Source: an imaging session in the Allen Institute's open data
# Familiar pictures slowly reset the level of inhibitory activity in mouse visual cortex

A mouse watches eight familiar photographs, each flashed over and over before giving way to another. The inhibitory neurons of its primary visual cortex settle at a level that depends on the picture, and one picture stands well above the rest. Its individual flashes evoke nothing special, but over several seconds most of the inhibitory population moves to a higher level, and it stays there, through the blank gaps too, until the picture is replaced. The lift is about four times the size of the average response to one flash.

That slow shift is the most unexpected thing in this session, and it fits a wider pattern. These cells carry quick, small visual signals on top of a large, slowly moving level, which is set by running, by reward and by what has recently been on the screen.

## The circuit and the experiment

Cortical inhibitory neurons fall into a few families, known from other work. Parvalbumin (PV) cells inhibit the bodies of excitatory neurons, and somatostatin (SST) cells inhibit their dendrites. VIP cells, common near the surface, mainly inhibit SST cells and are inhibited in return. Layer 1 adds neurogliaform cells, which give slow, diffuse inhibition. Because these families inhibit one another, more activity in inhibitory neurons need not mean more inhibition of excitatory ones.

Here all the families carried the calcium indicator jGCaMP8s, with nothing to tell them apart, so any family name below is a guess. The recording followed 799 cell bodies in one six-month-old female. They lay in eight planes, each 400 µm wide, from 39 to 330 µm deep, imaged about 9.5 times a second. Activity is given as the percentage by which fluorescence exceeded a cell's baseline (ΔF/F), and differences as percentage points.

The mouse was at a late stage of training in change detection. A picture appeared for a quarter of a second every 0.75 seconds. Licking when it changed earned water, and licking early postponed the change. A series of one picture typically lasted 19 seconds. Five minutes of grey screen came before and after the hour-long task, and ten showings of a 30-second film ended the session.

The mouse was skilled but impulsive. It caught 131 of 154 changes (85%), with a median delay of 0.36 seconds. It also licked at 26% of the repeated flashes that came after a three-second pause in licking. It ran for 38% of the task.

## One picture lifts the floor most

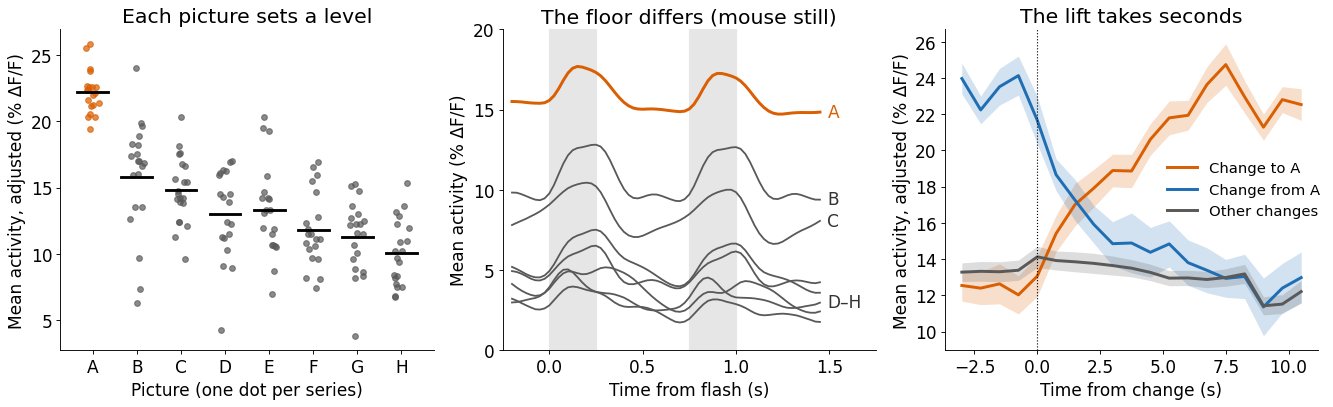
Call the leading picture A. Allowing for running, licking, reward and time in the session, the population averaged 22% during A and 10 to 16% during the other seven. All 20 series of A lay above the typical level of the rest, and none of 5,000 shuffles of the picture labels produced so high an average. On the same footing, 440 of the 799 cells (55%) were most active during A, with almost the same share in each half of the session.

A was the top of a graded range. With the mouse nearly still, the population sat at 16% during A, 11% during B, 9% during C and 3 to 6% during the remaining five. The differences among the lesser seven were themselves reliable, and similar in the two halves of the hour.

Yet the step in activity at each flash was ordinary: 2.4 points for A, and 1.8 to 3.3 for the others. Only 14% of cells gave their largest step to A, about what chance predicts. What differed was the floor from which each step began. A's excess over the others reached half its size in three to four seconds and levelled off near 10 points after six to nine seconds. It was undiminished beyond the thirtieth flash, and it drained away within about three seconds of the next change. The rise time is the least secure of these figures, because nearly every series of A began with a reward. Activity first failed to sink as it usually does after water, and only then rose.

Running does not explain the lift, and in fact hid part of it. The mouse ran less during A (3.6 against 7.7 cm/s), so with no allowance for behaviour A led only narrowly, at 18% against 10 to 16%. Nor is the lift glow from surrounding axons and dendrites, since 48% of cells still favoured A when that background was removed in full. A slow indicator piling up flash responses would predict larger steps for A, and there were none.

The grey screen offers a clue. There, the still mouse's cells averaged 10 to 12%, about their level under B. So most of the pictures seem to hold the inhibitory network below its resting level, while A releases it. Whether A takes it above rest is uncertain, because baseline fluorescence shifted over the session.

One possible mechanism uses the rivalry between SST and VIP cells. VIP cells favour weak contrast and SST cells strong contrast (Millman et al., 2020). If A is bland in the part of the scene that this patch of cortex sees, it may fail to recruit the cells that restrain the others. That is a guess, and it does not readily explain why cells that respond to each flash rose too. The pictures were not available to inspect, nor was pupil size, so A might instead alter arousal or gaze without causing running.

## Shallow cells rise before the flash, deep cells after it

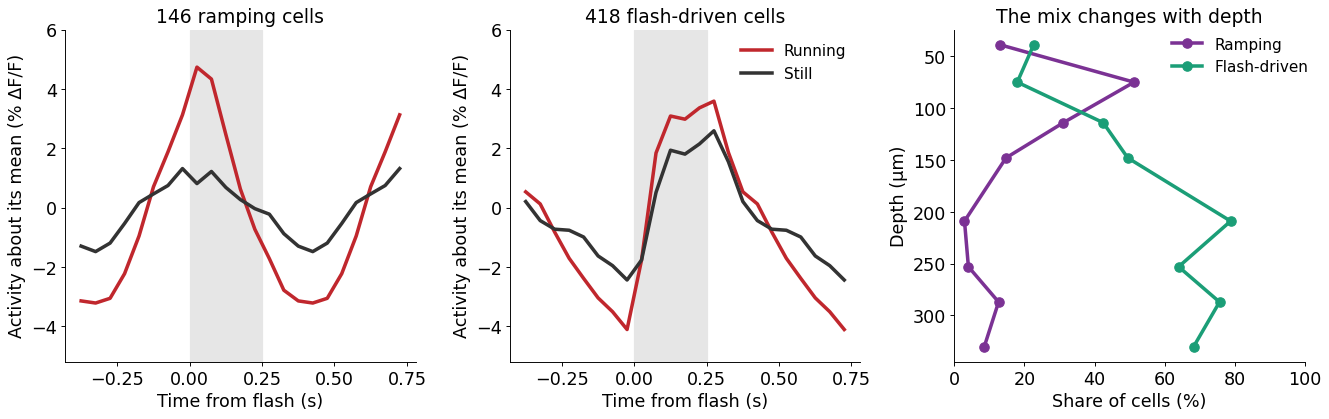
Within each flash cycle, two groups took turns. In 146 ramping cells (18%), activity climbed through the grey gap, peaked within a tenth of a second of the picture's arrival, and then fell. Random flash times yielded at most two such cells. Another 418 flash-driven cells (52%) sank through the gap and jumped within about a tenth of a second of picture onset.

Depth largely sorted them. Ramping cells made up 51% of the population at 75 µm and 31% at 114 µm, but only 7% below 200 µm, where 72% of cells were flash-driven. The shallowest plane had few of either, although its signals were also the faintest.

Running treated the groups differently. It roughly tripled the ramp, from about 2.5 to 7 points between trough and peak, and enlarged it to some degree in 92% of ramping cells. It enlarged the flash-driven response only by half, from 4.0 to 6.1 points.

VIP cells are known to ramp between familiar pictures in this task and to be suppressed when the pictures appear (Garrett et al., 2020). The ramping cells probably include many of them, while the flash-driven group is probably rich in PV and SST cells.

A ramp looks like anticipation, but recovery from inhibition would produce the same shape. One observation leans that way: ramping cells were less active during the task than on plain grey, 42% against 55 to 56% at similar running speeds. Each flash may briefly interrupt a drive supplied by the animal's state. The ramp did not simply scale with the cells' overall level, however. In the still mouse, picture A raised that level from 6% to 18% and left the ramp almost unchanged. No flashes were omitted in this session, so expectation could not be tested directly.

## A change is signalled once, even when the mouse misses it

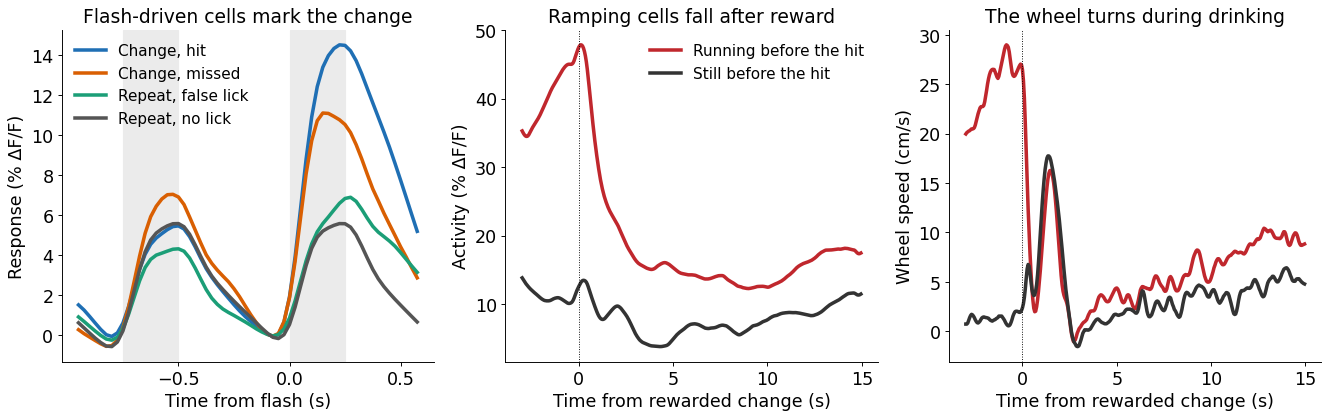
Flash-driven cells answered a new picture with a 12.9-point step, two and a half times the 5.1 points evoked by the preceding repeat. Across the whole population, 47% of cells responded reliably more to changes, and none reliably less.

Adaptation was essentially complete after one flash. Around missed changes, where drinking does not intrude, successive responses were 6.8 points before the change, 10.6 at the change and 6.4 at the next flash. Dozens more repeats brought no further decline. Nor did the hour tire the cells: responses to changes were 12.7 points in the first quarter and 13.2 in the last, and responses to repeats edged up from 4.7 to 5.3. The likely source is picture-specific adaptation in the excitatory inputs, with each new picture recruiting a rested set of them.

This signal reported the screen more than the decision. A repeat that drew a false lick evoked 5.8 points, barely above the 5.2 of an ignored repeat and far below a missed change. Hits did evoke more than misses, 13.3 against 10.6 points. But the two were indistinguishable in the first tenth of a second, so preparation to lick, or tissue movement accompanying it, may contribute to the later gap.

Eighteen of the 23 misses were changes to just two pictures, B and G. Those two evoked change responses as large as the rest (12.8 against 12.9 points), so their difficulty was not visible in this patch's summed response.

Misses also came when the inhibitory population was already most active. The mouse missed 14 of 51 changes in the top third of prior activity and 3 of 51 in the bottom third. False licks fell too, from 37% in the quietest state to 16% in the most active. The mouse was thus less ready to lick at all, perhaps from reluctance to interrupt a run. But high activity and fast running went together, and neither reliably predicted misses once the other and the picture were known.

## Reward quiets the network

Three to six seconds after a rewarded change, mean activity had fallen from 17% to 8%. It was reliably lower in 79% of cells and higher in fewer than 1%. Much of this followed from the mouse ceasing to run. Activity also fell, from 10% to 6%, on the 56 hits made from a standstill, about twice the 2-point decline seen in still spells without reward. Ramping cells stayed low for ten seconds or more, as did running.

A habit of this mouse separated movement from state. While drinking, it briefly spun the wheel to about 17 cm/s. Thirteen spontaneous bursts of the same speed and duration raised the ramping cells by 8 points. Sixty drinking bursts left them 1 point lower. Wheel movement alone was therefore not enough to drive the cells most tightly tied to running. Some deeper cells did brighten during drinking, as about a fifth of all cells did on hits from a standstill.

The fall in ramping cells contrasts with the cortex-wide activation of VIP cells by reward during initial learning of an auditory task (Szadai et al., 2022). Here the water was long familiar and expected. A plausible reading is that ramping cells follow an arousal signal, perhaps acetylcholine, that accompanies sustained running and drops during consumption. Neither that signal nor the posture behind the wheel movement was measured.

## Running excites most cells and suppresses a few, mainly on grey

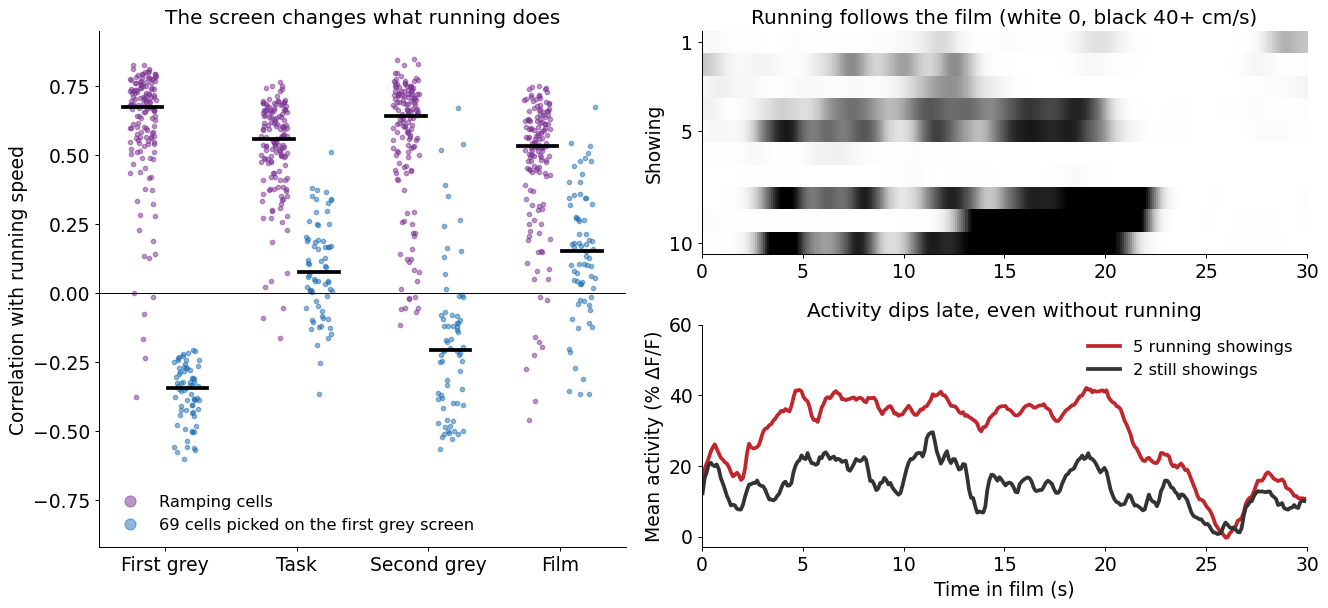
Running was the strongest measured influence on these cells. During the task, 89% rose with it and 3% fell, beyond what time-shifted running records produced. Recent wheel movement predicted 61% of the flash-to-flash variation in mean population activity on held-out series. It accounted for 43% in a typical ramping cell and 19% in a typical flash-driven cell.

On the opening grey screen, however, 69 cells became less active during running, with a median correlation to speed of −0.34. Fifty of them lay below 200 µm, and 60 were flash-driven. During the task the group's suppression vanished (+0.08). When the grey screen returned an hour later, so did the suppression (−0.21), with 57 of the 69 negative again. That return argues against both drift and a lucky choice of cells. Their apparent positive link to running during the film disappeared once the film's own time course was allowed for.

The same cells were strongly driven by the film. In the still mouse it raised them 14 points above their grey-screen level, against half a point for a typical other cell.

This is what one would expect of cells that receive both running-related inhibition and visual excitation that running amplifies. On grey only the inhibition would show, and with pictures the two would cancel. PV cells are the closer match in other work. Dipoppa et al. (2018) found that running suppressed many upper-layer PV cells on a grey screen, yet enlarged PV cells' visual responses. SST cells also depend on context, but they lose their running response in darkness and keep it on grey (Pakan et al., 2016). The size of the suppression here is uncertain, because the surrounding tissue brightened during running. Much of the dip, especially on the second grey screen, shows only once that glow is removed.

## The film moved the mouse as well as the cells

The film carried no reward, yet the mouse's running was locked to it. The animal ran for 54% of the time between seconds 3 and 21, and for under 1% between seconds 23 and 28. All five showings with sustained running ended in a stop between 20.6 and 23.0 seconds, while two with shorter runs had stopped by second 15. Randomly shifted running records lined up this well about once in a thousand tries.

The inhibitory population followed the same outline on all ten showings. It fell from 37% in the earlier stretch to 11% in the later one on the five with sustained running. On two showings when the mouse stayed still, it fell as well, from 18% to 7%, and 79% of cells took part. High activity did not require much running, either. On the very first showing the mouse moved little, yet the earlier stretch reached 39%.

The film therefore seems to reach these cells by two routes: through vision or arousal even in a still mouse, and indirectly by starting and stopping the animal. A response that repeats on every showing is not necessarily all visual. Something in the late scene may make the mouse freeze, or a loss of visual motion may remove its urge to run. The footage was not available to decide.

## Upper cells share the lift, deep cells differ

Sideways distance mattered little. Flash-to-flash fluctuations left unexplained by picture and behaviour had a correlation of 0.21 between cells within 100 µm in one plane, and 0.17 beyond 250 µm. The decline was reliable but small. Cells stacked more than 200 µm apart in depth shared less, 0.13. Functional kind could outweigh distance: two ramping cells more than 250 µm apart (0.24) were more alike than a ramping cell and a nearby flash-driven one (0.19).

Picture preferences grew steadily more varied with depth. In the top three planes, two cells' profiles across the eight pictures correlated at about 0.4 on average. In the deepest two, the figures were 0.09 and 0.04. Most of the upper cells' agreement was their shared lift under A, and across the other seven pictures it was only about 0.1 to 0.2. The share of cells most active during A fell from 60 to 68% in the upper five planes to 33% in the deepest two. The deep cells were not merely noisy, since each one's own profile repeated across separate series with a median correlation above 0.9.

The lift may thus reach the upper cells through one broad input, as long-range or modulatory axons near the surface could supply. In deep cells individual preferences dominate, perhaps inherited from particular sets of nearby excitatory neurons. Neither connection was observed here.

## How far this reaches

These are correlations from one patch of cortex in one mouse on one day, and the excitatory neurons were invisible. The focal planes drifted by less than a micrometre over the session, and at most one cell appeared to be counted in two planes. Some deep cells showed brief, mirror-image brightening and dimming around licks. That probably reflects tissue movement, and it is not treated here as a licking signal.

The ramp, the change response and the effect of running agree with earlier work. The slow, picture-dependent level most needs repeating. If it comes from local image content, another patch of the visual map should be lifted most by a different picture. If it comes from the animal's state, picture A should lift them all.

